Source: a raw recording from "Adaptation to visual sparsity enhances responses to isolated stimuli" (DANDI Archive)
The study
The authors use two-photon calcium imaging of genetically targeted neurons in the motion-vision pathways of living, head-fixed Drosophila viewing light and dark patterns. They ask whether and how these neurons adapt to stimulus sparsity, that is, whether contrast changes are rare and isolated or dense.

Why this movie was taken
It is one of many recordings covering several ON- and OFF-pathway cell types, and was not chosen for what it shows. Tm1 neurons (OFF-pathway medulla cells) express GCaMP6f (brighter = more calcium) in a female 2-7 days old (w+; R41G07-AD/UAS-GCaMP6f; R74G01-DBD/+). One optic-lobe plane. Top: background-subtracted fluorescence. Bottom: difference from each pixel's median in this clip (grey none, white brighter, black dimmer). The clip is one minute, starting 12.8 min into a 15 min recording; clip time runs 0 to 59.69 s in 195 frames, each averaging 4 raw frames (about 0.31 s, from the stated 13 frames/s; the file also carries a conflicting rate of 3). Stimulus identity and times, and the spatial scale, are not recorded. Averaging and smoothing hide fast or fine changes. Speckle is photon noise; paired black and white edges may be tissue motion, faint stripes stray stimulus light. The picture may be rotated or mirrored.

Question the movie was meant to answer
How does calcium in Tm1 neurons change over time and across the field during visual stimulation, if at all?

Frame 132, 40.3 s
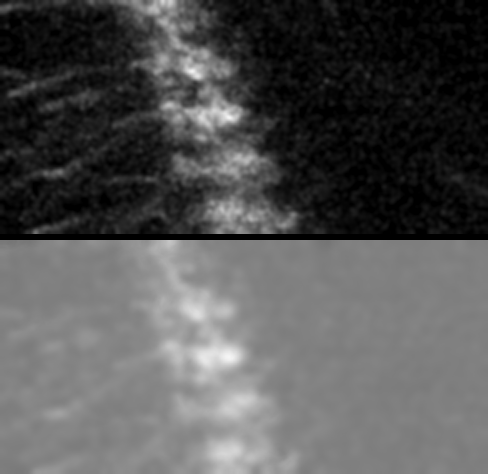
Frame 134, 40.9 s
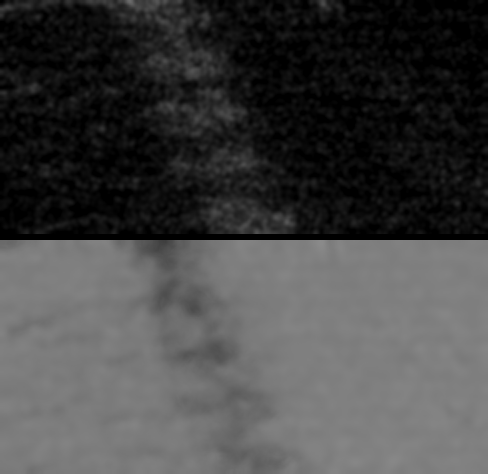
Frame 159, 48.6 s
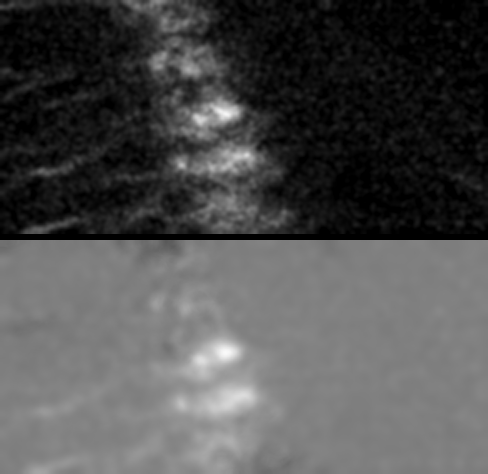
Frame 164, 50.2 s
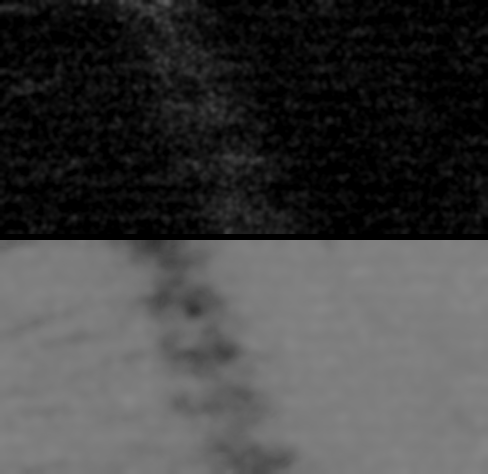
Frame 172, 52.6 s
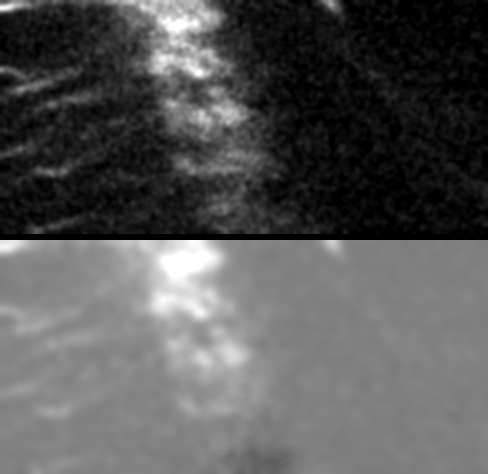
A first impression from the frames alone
A response stalls in single clusters instead of sweeping through the array. Seen: at 47.7 s one cluster is much brighter than those on either side. At 48.6 s the same cluster is still very bright and its neighbour nearer the first end is also bright, while the outer first end and the far tip are low. By 49.2 s all have collapsed. So the strongest response held in one place for nearly a second, and one sampled peak added a cluster toward the first end, unlike the ordinary one-frame sweep to the far end. Inference: small, slow or flickering dark elements, or two bouts on the same columns; a local amplification of a few columns is less likely but would be important. It also shows that clusters can respond nearly independently, so calcium does not simply spread between them.

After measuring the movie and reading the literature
A "stalled" fly response was two separate flashes
A cluster of nerve cells in a fly's visual system that seemed to stay lit for nearly a second actually lit up, dimmed by about two fifths and lit again, which is ordinary for this recording and probably follows the unrecorded picture shown to the fly.

Two tests the claim needs could not be run: the raw frames and the stimulus record were not supplied. What follows rests on all 195 four-frame averages.

The reader saw a Tm1 cluster bright at 47.7 s and again at 48.6 s and inferred that a response had stalled there. Both stills are described correctly, but a frame between them changes the story. The band was quiet at frame 154. The first end lit at 155; at 156 the whole array was active, with cluster C at 1.93 times its median against 1.44 and 1.20 for its neighbours. At 157 C fell by 42% (95% interval 37-47%), and the drop appears in 25 of 25 shifted regions. At 158 a second rise began, largest at the first end, and B, C and D were highest at 159. B had been active at 156 already, so it was not recruited after C. Choosing stills created the apparent hold; averaging could hide finer timing but could not make the trough.

Not everything fits a pair of clean waves. Four of five clusters dip, but the first-end cluster A0 does not, and only B and C give two formal peaks. The outer corner of the far tip responded to the first event one frame late and only weakly to the second. C also exceeds what the other clusters predict by 2.8 and 2.4 SD at its peaks, though residuals of at least 2.5 SD occur at eight frames. I am therefore confident that C responded twice, less so that each response crossed the whole array.

The pattern is common in this clip. C has 14 close peak pairs, 13 with a deep trough, and in all 14 the first end rises again between the peaks. First-to-far order is general: correlation is 0.66 at one frame's lag against at most 0.14 for shifted traces, although only 19 of 33 individual first-end peaks show that lag at the far cluster. Such rapid pairs are rare in the other Tm1 movies (0-2 per cluster) and the Mi1 movies; the L1 movie is uninformative.

The cause is untested. Contrast crossing the columns twice, stronger over C, would suffice; local amplification has no specific support. Separable clusters are expected, as Tm1 terminals respond to dark bars within a constrained region (PMC8371135), and both other Tm1 movies show stronger single-cluster activity (12 and 32 frames against 2). The authors' abstract mentions neither sweeps nor stalls; their paper was not available.

The reader's refutation is partly met: two responses, only one of them clear at the extreme far tip.

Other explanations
(1) One sustained or stalled response in C: about 0.03. For: high at 156 and 159. Against: trough, re-rise. Slow decay is not a good bridge, though it varies: after 32 C peaks the median next-frame level is 0.52 of peak (0.28-1.00), and 9 of 32 fall to 0.16 or less in two frames.
(2) Local or flickering dark element over C's columns adding to broader responses: about 0.35 as a contributor, compatible with the best explanation. For: C excess at both peaks, A0 without a dip. Needs stimulus data.
(3) One prolonged stimulus at the first end with flicker farther along: about 0.15. For: A0 flat at 155-157. Against: A0 and A1 rise again at 158.
(4) Intrinsic local amplification of C: about 0.04. For: excess at both peaks. Against: residuals of at least 2.5 SD occur at 8 frames; unequal contrast predicts the same.
(5) Motion, focus or laser artefact: about 0.02. Against: trough survives 25 of 25 ROI shifts; A0 does not dim. For: 2.1 px sideways shift at 157.
(6) Reader's claim that clusters respond nearly independently: weak here, adjacent clusters correlate 0.87-0.92; separate columnar neurons would be expected anyway.

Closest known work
PMC8371135 (opened, passages read), the nearest: Tm1 axon terminals with GCaMP6f respond to OFF bars within a constrained screen region and not to ON bars. Same: local Tm1 responses, which predict separable clusters. Differs: lobula terminals, known bars, receptive-field averages, no paired events. Left as new: nothing beyond a description of one clip.
PMC10256145 (opened, passages read): Tm1 step responses shrink and change time course with a dynamic surround; cites a 27-degree receptive-field width. Same: cell type, indicator, context-dependent strength. Differs: controlled stimuli, single cells, axon terminals.
PMC11450186 (not opened, abstract): luminance gain control in transmedullary neurons with local pooling; only loosely related.

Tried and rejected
Raw-rate kymograph: impossible; kymograph of all averaged frames used. Global dimming, drift, saturation: do not explain the trough. ROI choice: 25 shifts and block bootstrap keep it. The linear lower panel repeats it for C: +161, +19, +78, +191 at 156-159. Slow decay: weak, decay is variable. Reverse recruitment C to B: not supported by the full sequence. My first draft called both events complete waves; narrowed, since only 2 of 5 clusters have two formal peaks.

